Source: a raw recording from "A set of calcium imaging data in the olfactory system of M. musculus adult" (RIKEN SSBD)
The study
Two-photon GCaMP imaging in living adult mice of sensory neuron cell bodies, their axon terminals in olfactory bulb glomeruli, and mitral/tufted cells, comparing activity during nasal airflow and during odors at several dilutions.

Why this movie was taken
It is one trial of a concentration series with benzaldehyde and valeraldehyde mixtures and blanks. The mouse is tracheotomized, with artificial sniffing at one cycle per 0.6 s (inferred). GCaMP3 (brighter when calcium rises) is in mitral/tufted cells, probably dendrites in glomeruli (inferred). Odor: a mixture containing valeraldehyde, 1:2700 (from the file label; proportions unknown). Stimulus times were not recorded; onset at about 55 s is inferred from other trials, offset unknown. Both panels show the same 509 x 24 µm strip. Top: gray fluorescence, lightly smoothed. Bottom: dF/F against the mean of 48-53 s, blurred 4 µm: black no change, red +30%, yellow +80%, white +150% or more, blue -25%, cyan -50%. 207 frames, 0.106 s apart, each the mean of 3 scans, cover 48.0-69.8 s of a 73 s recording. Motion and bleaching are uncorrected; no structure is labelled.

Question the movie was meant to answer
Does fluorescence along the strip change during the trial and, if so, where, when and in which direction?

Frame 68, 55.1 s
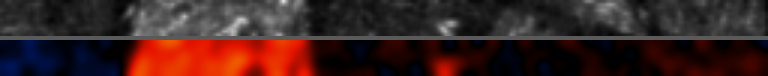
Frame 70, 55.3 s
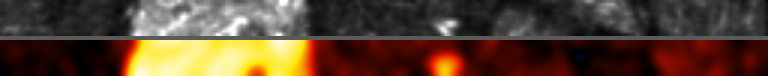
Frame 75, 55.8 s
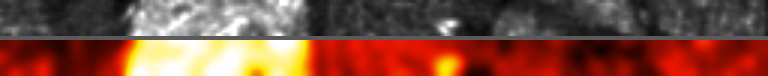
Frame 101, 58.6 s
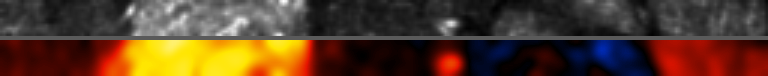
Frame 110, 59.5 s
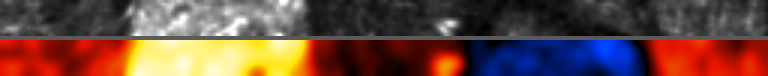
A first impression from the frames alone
Odor suppression of the pair first appears at one small spot, and that spot was among the strongest airflow followers. Seen: when the pair is lifted by odor (55.8-56.7 s, about frames 75-83), this spot stays near baseline while tissue around it is raised. By 57.3 and 57.9 s (about frames 89-95) it is below baseline while its surround is still at or slightly above baseline. From 58.6 s the reduction occupies the whole patch, and the deepest point at 61.2 s lies at about the same place. At the airflow peak of 50.8 s, the same spot was among the brightest in the patch. The notes average over the pair and miss this. Inference: one airflow-driven dendrite or cell may receive odor inhibition, or lose input, about a second before its neighbours, or inhibition may cover all the tufts while only this one lacks odor excitation to hide it. Either way, tufts within one apparent glomerulus would differ. Local depth drift is an alternative, because a bright structure leaving focus would also give a focal decrease.

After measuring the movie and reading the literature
One small spot dims early in valeraldehyde trials
In one mouse, a roughly 10-micrometre spot in a patch of smell-relay neurons brightened less and dimmed earlier than the rest of its patch in both trials with a valeraldehyde mixture, but did not stand out from equally bright tissue in two benzaldehyde trials, and the cause is untested.

Tests that could not be run come first: no calcium-independent reference, no other planes, no cell or glomerulus labels. Cause and cell identity are therefore untested, and a depth shift is unlikely but not excluded.

Two neighbouring patches pulse with each artificial sniff. A valeraldehyde mixture first lifts and then dims them. The first reader saw one small spot in the brighter patch dim first. In this movie that holds: of 71 other discs placed over the pair, none responded less at 55.6-57 s and none fell earlier.

Before odor, spot and surrounding ring pulse equally (0.169 and 0.175). At odor onset both rise, but the ring reaches about +0.4 and the spot at most +0.22. Sniff-phase-matched, their ratio departs at frame 71 (z -3.6) and reaches -0.32 at frame 78 (z -8.4); the spot is below its own baseline from 56.04 s. The claim that it was a stronger airflow follower fails: it sits at the 50th percentile of its patch and is merely brightest.

Brightness matters. In all four odor trials brighter pixels of this patch respond less, as expected if out-of-focus odor light adds everywhere. At matched brightness the spot is still lower in 2 of 2 valeraldehyde trials (-0.02 vs +0.19 and -0.09 vs +0.02; -0.13 vs +0.03 and -0.15 vs -0.09). In 2 of 2 benzaldehyde trials it is not special (1.06 vs 1.06; 0.20 vs 0.18, brighter bins) and 5 of 82 and 11 of 89 discs are lower. The time lead also shrinks: 0.4-1.2 s here, one or two frames at 1:900, none with benzaldehyde. The two odors may have been imaged in slightly different planes, so odor specificity is not secure. The blank shows no deficit but has little sniff modulation and is offset.

Simulated sideways shifts are too small to explain it. Averaging three scans limits timing but treats spot and surround alike. Local deficits of similar size occur elsewhere in the strip.

My reading (inference, about 50%): one airflow-driven element with little valeraldehyde excitation, or earlier suppression, whose neighbours' excitation hides or delays the common fall. Nearest opened paper: PMC5890244, sister mitral/tufted cells of one glomerulus differing in polarity and timing. What is left as new is one spot, in one mouse, in 2 of 2 valeraldehyde trials, parting from neighbours with equal airflow modulation. The source paper could not be found or read.

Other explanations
1. Common suppression of in-focus structure plus additive out-of-focus odor signal, which lifts dim pixels more in percentage terms (about 30% as the main cause in Val; likely the main cause in Bz). For: brighter pixels of B respond less in all 4 odor trials (Spearman -0.45 to -0.57); matching brightness shrinks the gap and the lead; Bz gap vanishes. Against in Val: a gap remains in every bin, and the spot is far from equally bright patch A pixels. Local structure gain falls at 55.8-56.0 s in the spot and 56.2-56.6 s in the rest of B, but that fit is noisy.
2. Odor-locked depth shift (about 15%). For: no red reference; resting spot/ring brightness varies between trials 1.5-2.3; in Val 1:900 the ratio recovers only to 0.84. Against: the ratio departs 0.2-0.3 s after the first odor rise, recovers to 0.96-0.97 in three of four trials, texture at the right end stays at 0.96-0.97 correlation in Val 1:2700, and sigma 4-px blurs give only -8 to -13% in odor trials.
3. In-plane motion (<3%): simulated shifts too small.
4. Detector offset or saturation (<3%): opposite signs of absolute change, no clipping.
5. Blood absorption (<5%): expected to be slower (established knowledge, not tested here).

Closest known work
Nearest: PMC5890244 (opened, passages): sister mitral/tufted cells of the M72 glomerulus in awake mice respond diversely; for all but the strongest ligand roughly one third were first excited, one third first inhibited. Same: elements sharing a glomerulus can differ in polarity and time. Different: electrophysiology of identified sisters, not a spot in a dendritic patch. Left as new here: only that elements with equal airflow modulation part at odor onset, in one spot and 2 of 2 valeraldehyde trials.
PMC8059884 (opened, passages): suppressive calcium responses of M/T cells nearly always accompany reduced glutamate. In the passages read, compared per glomerulus, not within one.
PMC11908152 (opened, passages): suppressed and non-monotonic M/T glomeruli; differences between glomeruli.
PMC6175855 (opened, passages): neuropil follows input while fewer mitral cells respond to laser than to odor; no early focal suppression.
PMC7335155 (opened, passages): antagonism in sensory neurons; cites Inagaki et al. on their inhibition.
PMC4219419, PMC6597857, PMC13116878: title and abstract opening only.

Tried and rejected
Strong airflow following: rejected. In-plane motion, clipping, duplicate frames, detector offset: rejected. Brightness alone: enough for both Bz trials, explains part of both Val trials. A general lead of about 1 s: rejected, 1 of 4 trials. Local deficits being unique to the spot: rejected. Apparent 0.2-0.5 px shifts of patch B at odor onset are probably brightness-pattern changes, since the right end showed about 0 then. Averaging: each frame is the mean of 3 scans (0.106 s) and the strip is enlarged and smoothed; this limits timing to about a frame and blurs edges, but identical processing of spot and surround should not create a local deficit present only after odor (inference). The fixed 48-53 s baseline samples sniffs unevenly, answered by phase matching. Local-gain fit inside the spot is noisy in the blank (SD 0.14). A registration script failed and was rerun.

